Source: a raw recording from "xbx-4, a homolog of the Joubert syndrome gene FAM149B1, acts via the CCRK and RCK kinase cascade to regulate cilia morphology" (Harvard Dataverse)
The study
The authors examine XBX-4, the worm homolog of the Joubert syndrome protein FAM149B1, in sensory cilia of live C. elegans, comparing wild type with mutants of dyf-18, which encodes the worm CCRK kinase.

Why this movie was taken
It is one of many recordings made to look for movement of tagged XBX-4 in amphid, phasmid and AWA cilia, using kymographs and particle velocities. The deposit includes recordings used for kymographs and others filed as not moving or discarded; which group this one belongs to is not stated. Here the worm is wild type and the field is the head at the amphid cilia. Grey is XBX-4::GFP (488 nm), expressed from the xbx-4 promoter (promoter and tag order inferred from the file name); dendrites and tissue autofluorescence may also appear. Single plane, 240 frames, 0.301 s apart, 0 to 71.9 s, 0.133 µm per pixel (512 x 512). No stimulus is recorded; age, immobilisation and body orientation are unknown. Lightly smoothed, fixed contrast with gamma 0.5, no bleach correction; the brightest spots may clip. The stack appears motion-aligned, so shifting black edges and whole-image jumps or rotations may be artefacts.

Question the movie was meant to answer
Does any XBX-4::GFP signal change position along the amphid cilia over time, and if so in which direction and how fast?

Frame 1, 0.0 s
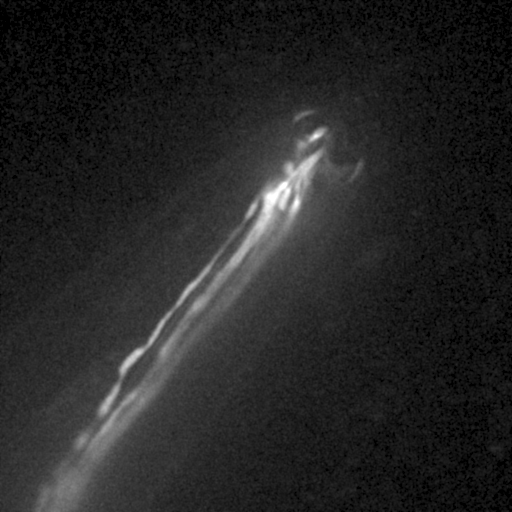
The amphid is a paired sense organ in the worm's head. On each side, twelve ciliated sensory neurons send dendrites forward to the nose, and many of their cilia are bundled in a channel open to the outside. Cilia contain no ribosomes, so their proteins come from the dendrite, pass the transition zone at the base, and either diffuse or ride intraflagellar transport (IFT). In other work on amphid cilia, an IFT protein moved outward at 0.74 µm/s in the middle segment, where kinesin-II and OSM-3 cooperate, and at 1.15 µm/s in the distal segment, where OSM-3 works alone, and it also travelled back toward the base [PMC2268012]. CCRK-family kinases such as DYF-18 help control cilium length and shape, and probably IFT. The experiment asks whether XBX-4 is carried along the cilia; at 0.3 s per frame, such trains should be trackable.

At the start, XBX-4::GFP occupies the dendrites as well as the cilia. It is strongest where the dendrites end, in short elongated profiles that are probably ciliary bases and proximal segments, and then tapers over roughly 8-10 µm toward the nose. Electron microscopy gives 8-10 µm for two of the channel cilia and transition zones staggered by about 3 µm [PMC3965213], which fits these staggered profiles. One separate dendrite bears swellings, perhaps varicosities or local cargo. The curved signals at the nose could be other sensory endings or autofluorescence. A single frame cannot distinguish a moving pool from a stationary one.

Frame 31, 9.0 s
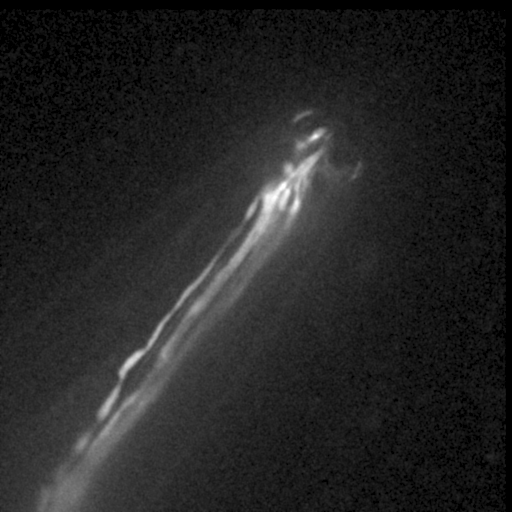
XBX-4::GFP keeps the same distribution over these 9 s: the concentrated pools at the ciliary bases, the taper toward the nose and the dendritic signal all persist, with no redistribution between them. The signal does fade by about 8%, equally in the cilia and in the dendrites, as expected from photobleaching rather than from protein leaving one compartment for another. The swellings along the separate dendrite hold their spacing and move no more than about 0.3 µm relative to the ciliary bases. Cargo carried steadily at about 1 µm/s would have advanced roughly 9 µm, so these are more likely varicosities filled with XBX-4, or anchored cargo, than travelling packets.

A constant pattern does not mean the protein is immobile. At the IFT speeds cited earlier, a train would cross a 9 µm cilium in about 8-12 s, and balanced entry and return, or diffusion, would leave the overall profile unchanged. Traced frame by frame along the cilia, no outward or inward track stands above the fluctuations, but faint trains could still be hidden against the bright pool. So far, no directional XBX-4 movement can be resolved.

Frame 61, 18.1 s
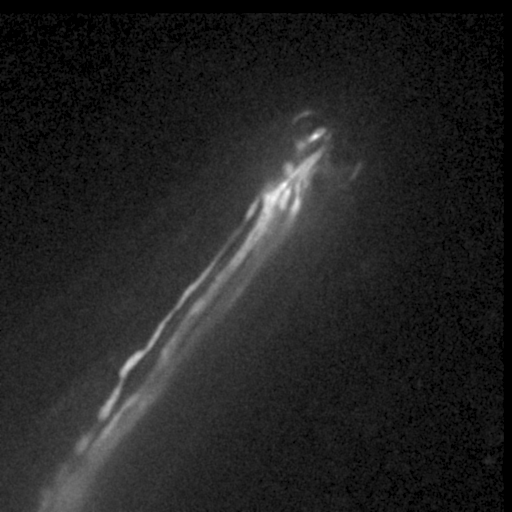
XBX-4 remains in the same arrangement, with pools at the ciliary bases, a taper toward the nose and filled dendrites. No bright packet leaves a base or advances along a cilium. Over 18 s the swellings on the separate dendrite shift only about 0.4-0.5 µm relative to the bases, largely sideways and together with thickenings on neighbouring dendrites. That shared shift, below 0.03 µm/s, is far slower than motor transport and looks like a slight swing of the head, which strengthens the case for filled varicosities or anchored cargo.

The whole array keeps dimming: cilia and dendrites have each lost about 17-18% of their starting signal, in step, with no matching gain farther out in the cilia. Photobleaching is therefore much likelier than export of XBX-4. The curved endings at the nose also change outline slightly, probably through focus or nose movement.

The persistent pools could be held by binding near the ciliary base or continually refilled by diffusion; an unchanged pattern cannot separate these. Weak IFT trains remain possible, because a train adding only a few per cent to the local signal would be lost against the pool.

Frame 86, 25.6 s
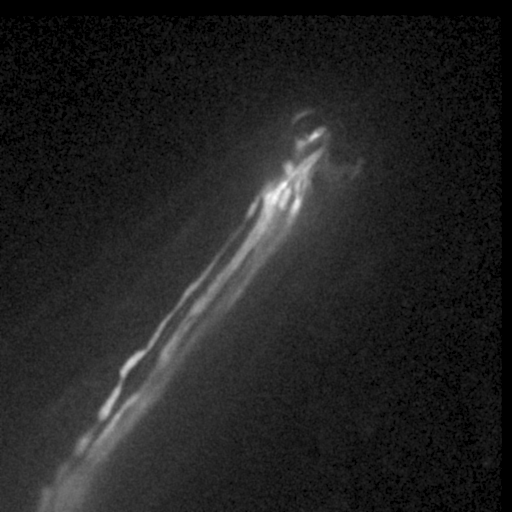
XBX-4::GFP keeps its layout through 25.6 s, with its pools at the ciliary bases, its taper along the cilia and its signal in the dendrites. No packet can be followed from a base toward the nose or back. The swellings on the separate dendrite keep their shape and spacing, so an ongoing stream of motor-driven cargo is an unlikely explanation for them.

Cilia and dendrites go on fading together, to about three quarters of their starting signal by 25.3 s, so the dimming at the bases is still best explained by photobleaching.

Only in the final frame does the view change: neighbouring dendrites in the bundle stand out as distinct strands and the bases at its edge look crisper, while the front of the separate dendrite becomes fainter. The change comes abruptly and over many micrometres at once, as expected if the head begins to tilt or shift through the focal plane, rather than if XBX-4 was redistributed.

The steady pattern of the pools still fits either retention near the base or continuous exchange. A packet that raised the local signal by several per cent should have shown in the cilia by now; fainter traffic cannot be excluded.

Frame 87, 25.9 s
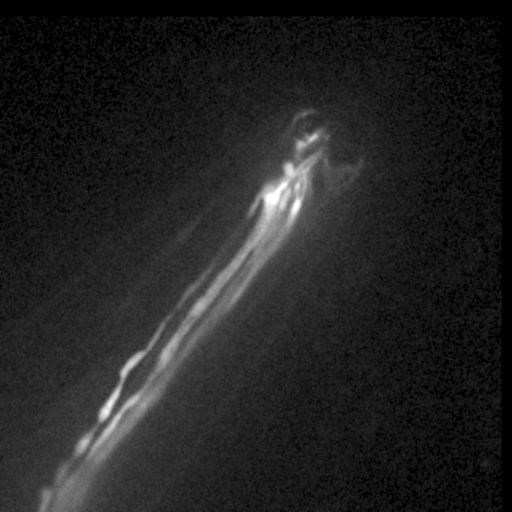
The head has probably twitched or rolled slightly through the focal plane, while XBX-4 itself has most likely stayed where it was. The change began in the previous frame and most of it is completed in this 0.3 s step. The separate dendrite fades and blurs along roughly 10 µm behind its ciliary base, yet its swellings farther back become about half again as bright while staying in place. At the same time the far edge of the dendrite bundle sharpens, the main cluster of bases brightens by about 40%, the outer part of the cilia dims, the faint endings beside the nose become clearer, and a faint parallel process appears outside the bundle.

Motors at about 1 µm/s would carry XBX-4 only about 0.3 µm in this time, and cytoplasmic diffusion is also too slow to empty such a length of dendrite. The brighter bases therefore should not be read as XBX-4 delivery. In a kymograph, this shift appears as a horizontal step at many positions at once, unlike the slanted track of an IFT train. No such track is resolved in the cilia here.

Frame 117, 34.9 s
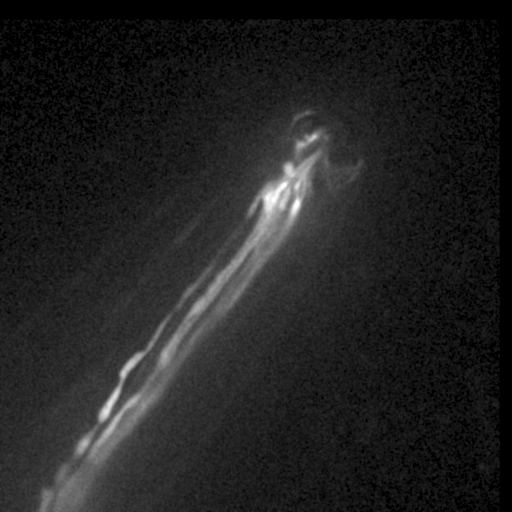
XBX-4::GFP keeps its general distribution for another 9 s, and the head largely stays in the position it took at the twitch. The faint process outside the bundle and the clearer endings beside the nose persist, so that shift was a change of posture or focus rather than a passing wave of protein. The head has begun to settle back, though: by 34.9 s nearly a fifth of the change in view at the cilia has reversed.

The swellings on the separate dendrite stay put, as do the thickenings on a dendrite within the bundle. Local widenings filled with XBX-4, or anchored material, therefore remain likelier than moving cargo in both.

The far side of the bundle and the main base cluster dim, while the base of the separate dendrite becomes a little clearer. Overall the cilia and dendrites fade by a similar amount, about 8-9%, so photobleaching combined with this slow return explains the mixture better than export. A train at 0.7-1.2 µm/s could have covered 6-11 µm, yet no packet can be followed either way; faint IFT or diffusive exchange could still be hidden.

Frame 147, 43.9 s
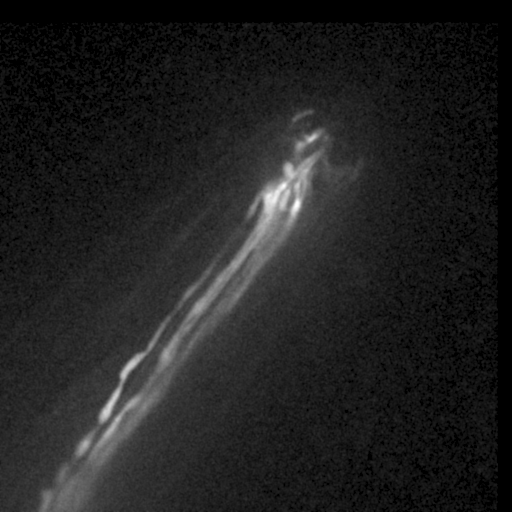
XBX-4 stays in its steady arrangement through 43.9 s: the pools at the ciliary bases, the taper toward the nose and the dendritic signal all persist, with no packet that can be followed in either direction. The swellings on the separate dendrite and the thickenings within the bundle show no displacement beyond about 0.3 µm in 9 s, so neither behaves like cargo in sustained motor transport.

The head continues to settle back slowly: about 30% of the change in view at the cilia made by the twitch has now reversed, although the faint process outside the bundle remains. Photobleaching goes on beneath this, taking another 8-9% from both cilia and dendrites. The faint ending beside the nose also loses brightness abruptly at about 43.3 s, too suddenly for bleaching, so a small nose or focus movement is likelier.

The unchanged pattern of the base pools, fading in step with the dendrites, suggests that XBX-4 is retained there or replaced as fast as it leaves. Weak IFT within the crowded cilia is still not excluded.

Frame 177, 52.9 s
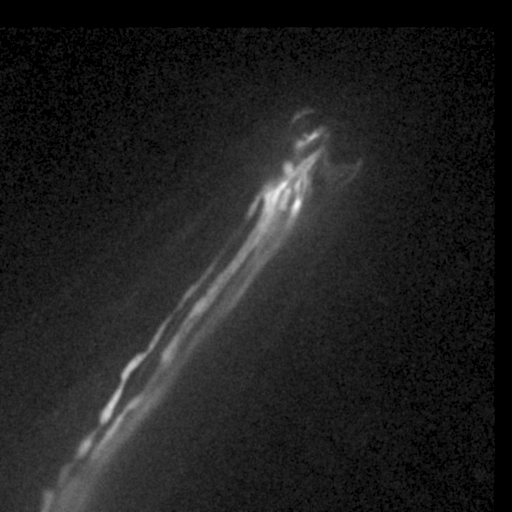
XBX-4::GFP keeps its general distribution for a further 9 s. The bases hold their pools relative to the dendrites, the signal still tapers toward the nose, and no packet can be securely followed out from a base or back to it. In one cilium a faint streak, only about 4% above its surroundings, seems to run outward from near the base over roughly 42-50 s, at about 0.7 µm/s and then faster. That pace would suit IFT, but the streak barely stands out from fluctuations of similar size, so it is a candidate and not a measurement.

The swellings on the separate dendrite and the thickenings within the bundle stay within about 0.3 µm of their earlier places, but all shift sideways together by about 0.2 µm, which suggests the head is swinging slightly rather than cargo moving.

The faint ending beside the nose stays dim until about 48 s and recovers by about 50 s, so its dimming was a passing fluctuation of posture or focus; bleaching could not reverse. Meanwhile the far side of the bundle and the process outside it fade, as the head goes on settling back from the twitch and the fluorescence bleaches.

This argues against large, sustained redistribution of XBX-4, but not against balanced exchange or faint IFT within the overlapping cilia.

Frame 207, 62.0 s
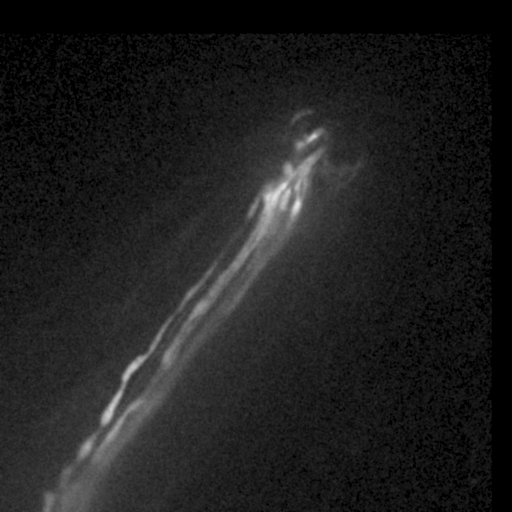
XBX-4::GFP again keeps its arrangement: the pools at the ciliary bases, the taper toward the nose and the dendritic signal all last through another 9 s, and no packet can be followed along a cilium in either direction. The swellings on the separate dendrite and the thickenings within the bundle keep their spacing and shape, with any net drift below about 0.03 µm/s and mostly sideways in common, so they still look like XBX-4-filled widenings or anchored material.

Cilia and dendrites dim together by a further 8-10%, while the short bright profile near the tip stays at least as distinct and the outer part of the cilia hardly fades. This uneven change fits photobleaching combined with the head settling back: about half of the change in view at the cilia made by the twitch has now reversed. Protein leaving the bases for the ciliary tips could look similar, but the same pattern of return in structures outside the amphid cilia favours posture or focus.

For the cell, this means that XBX-4 keeps its concentration at the bases relative to the dendrites over about a minute, by retention or by balanced exchange. Weak IFT remains unresolved among the overlapping cilia.

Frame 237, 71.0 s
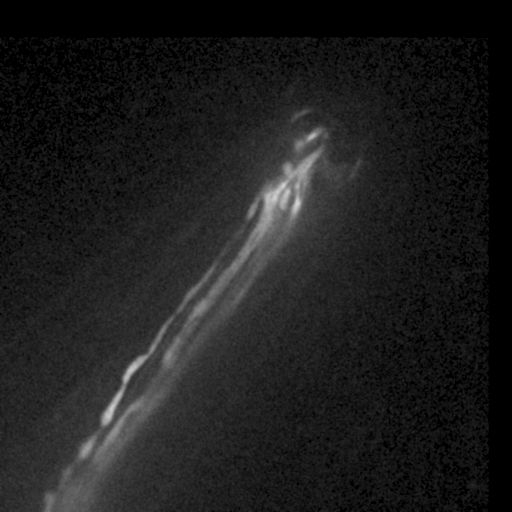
XBX-4::GFP ends this interval arranged much as it began the recording, with pools at the ciliary bases, a taper toward the nose and filled dendrites, though the signal has faded to about 61% of its start in cilia and dendrites alike. Over these last 9 s no packet can be followed along a cilium in either direction, and the swellings on the separate dendrite keep their places apart from a shared sideways shift of about 0.2 µm. A thickening within the bundle looks slightly longer and softer, but it does not progress along the dendrite as cargo would.

The main base cluster and the bundle dim, while the base of the separate dendrite becomes more distinct and the faint process outside the bundle fades. Protein is unlikely to be passing between these separate neurons. The view is coming back toward the one before the twitch, with about two thirds of the change at the cilia reversed, so a slow return of the head through focus, plus photobleaching, explains the mixture better.

Over 71 s, then, the neurons keep the same relative distribution of XBX-4, through retention or balanced exchange. No direction or speed for XBX-4 movement can be given, and faint IFT could still be hidden among the overlapping cilia. Photobleaching recovery at a base would test the alternatives.

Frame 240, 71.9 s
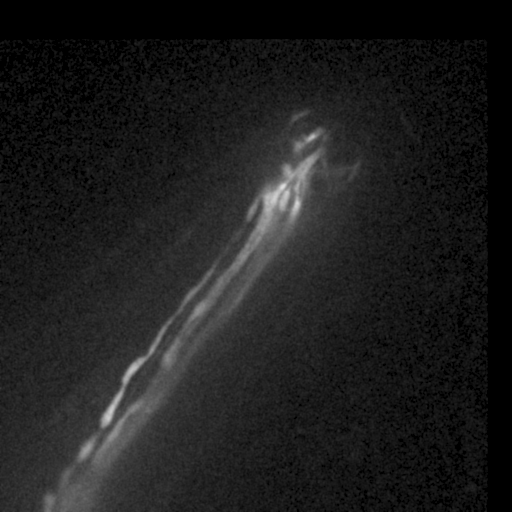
The amphid neurons keep XBX-4::GFP in the same arrangement over this last 0.9 s, with pools at the ciliary bases, a taper toward the nose and filled dendrites. The swellings on the separate dendrite and the thickenings in the bundle hold their places.

One point at the nose-ward edge of the main base cluster looks crisper and slightly brighter at the end, but it cannot be followed as a packet leaving the base. The fine endings around the nose also change outline slightly, so a small focus or posture change is the likeliest cause. IFT at 0.7-1.2 µm/s would carry a train only about 0.6-1.1 µm in this time, easily lost among overlapping cilia, so this short interval adds little against transport.

The conclusion from the full recording stands: XBX-4 keeps its concentration at the bases relative to the dendrites, by retention or balanced exchange, while the fluorescence as a whole fades. The movie gives no measurable direction or speed.

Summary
Amphid neurons send dendrites to the nose, where ciliary proteins enter through the base and move by diffusion or IFT. XBX-4::GFP fills the dendrites throughout, is strongest in profiles that are probably ciliary bases and proximal segments, and tapers over about 8-10 µm toward the nose. This relative arrangement persists from 0 to 71.9 s, so XBX-4 is either retained at the bases or replaced as fast as it leaves. The absolute signal does not hold: cilia and dendrites fade in step to about 61% of their start, as photobleaching would produce. At 25.6-25.9 s the head probably twitched: part of one separate dendrite dimmed while other structures brightened and sharpened within two frames, too fast for transport. The view then drifted back slowly, and at the cilia about two thirds of the change had reversed by 71 s. An ending beside the nose dimmed at about 43.3 s and recovered by about 50 s, again fitting focus or posture.

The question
No XBX-4::GFP movement along the amphid cilia can be established here, so there is no direction or speed to report. Traced frame by frame along four paths through the cilia, before and after the twitch, no outward or inward track exceeded chance fluctuations. An isolated packet that raised the local signal by about 10%, or about 6% in the first 25 s, would have been found at 0.8 µm/s. One faint outward streak over roughly 42-50 s, about 4% above its surroundings and at IFT-like speed, is at most a candidate. In other work, an IFT protein moves outward in these cilia at 0.74 and 1.15 µm/s [PMC2268012]; trains carrying little XBX-4, or overlapping in the bundle, could still be present. The change at 25.9 s is a posture or focus event.

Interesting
First, one dendrite carries a row of XBX-4-filled swellings. They could be varicosities or anchored membrane cargo; they are clearly present, but their nature is uncertain. A co-expressed cytoplasmic fluorophore and a membrane marker would separate these, and comparing ages and immobilisation would test for stress.

Second, swellings and bundle thickenings shift together relative to the bases by about 0.7-1.2 µm over the movie, mostly sideways and more for those farther back. That is a pivot of the head of about 1.5-2°, with at most 0.7 µm of shift along the dendrite, and not transport. I am fairly confident; an independent tissue marker and z-stacks would test it.

Third, XBX-4 is abundant in dendrites yet concentrated at probable ciliary bases, suggesting selective retention or restricted passage into the cilium. Larger volume or overlapping endings could also brighten the bases, so confidence is moderate. A transition-zone marker, normalisation to free fluorophore and photobleaching recovery at one base would test it.

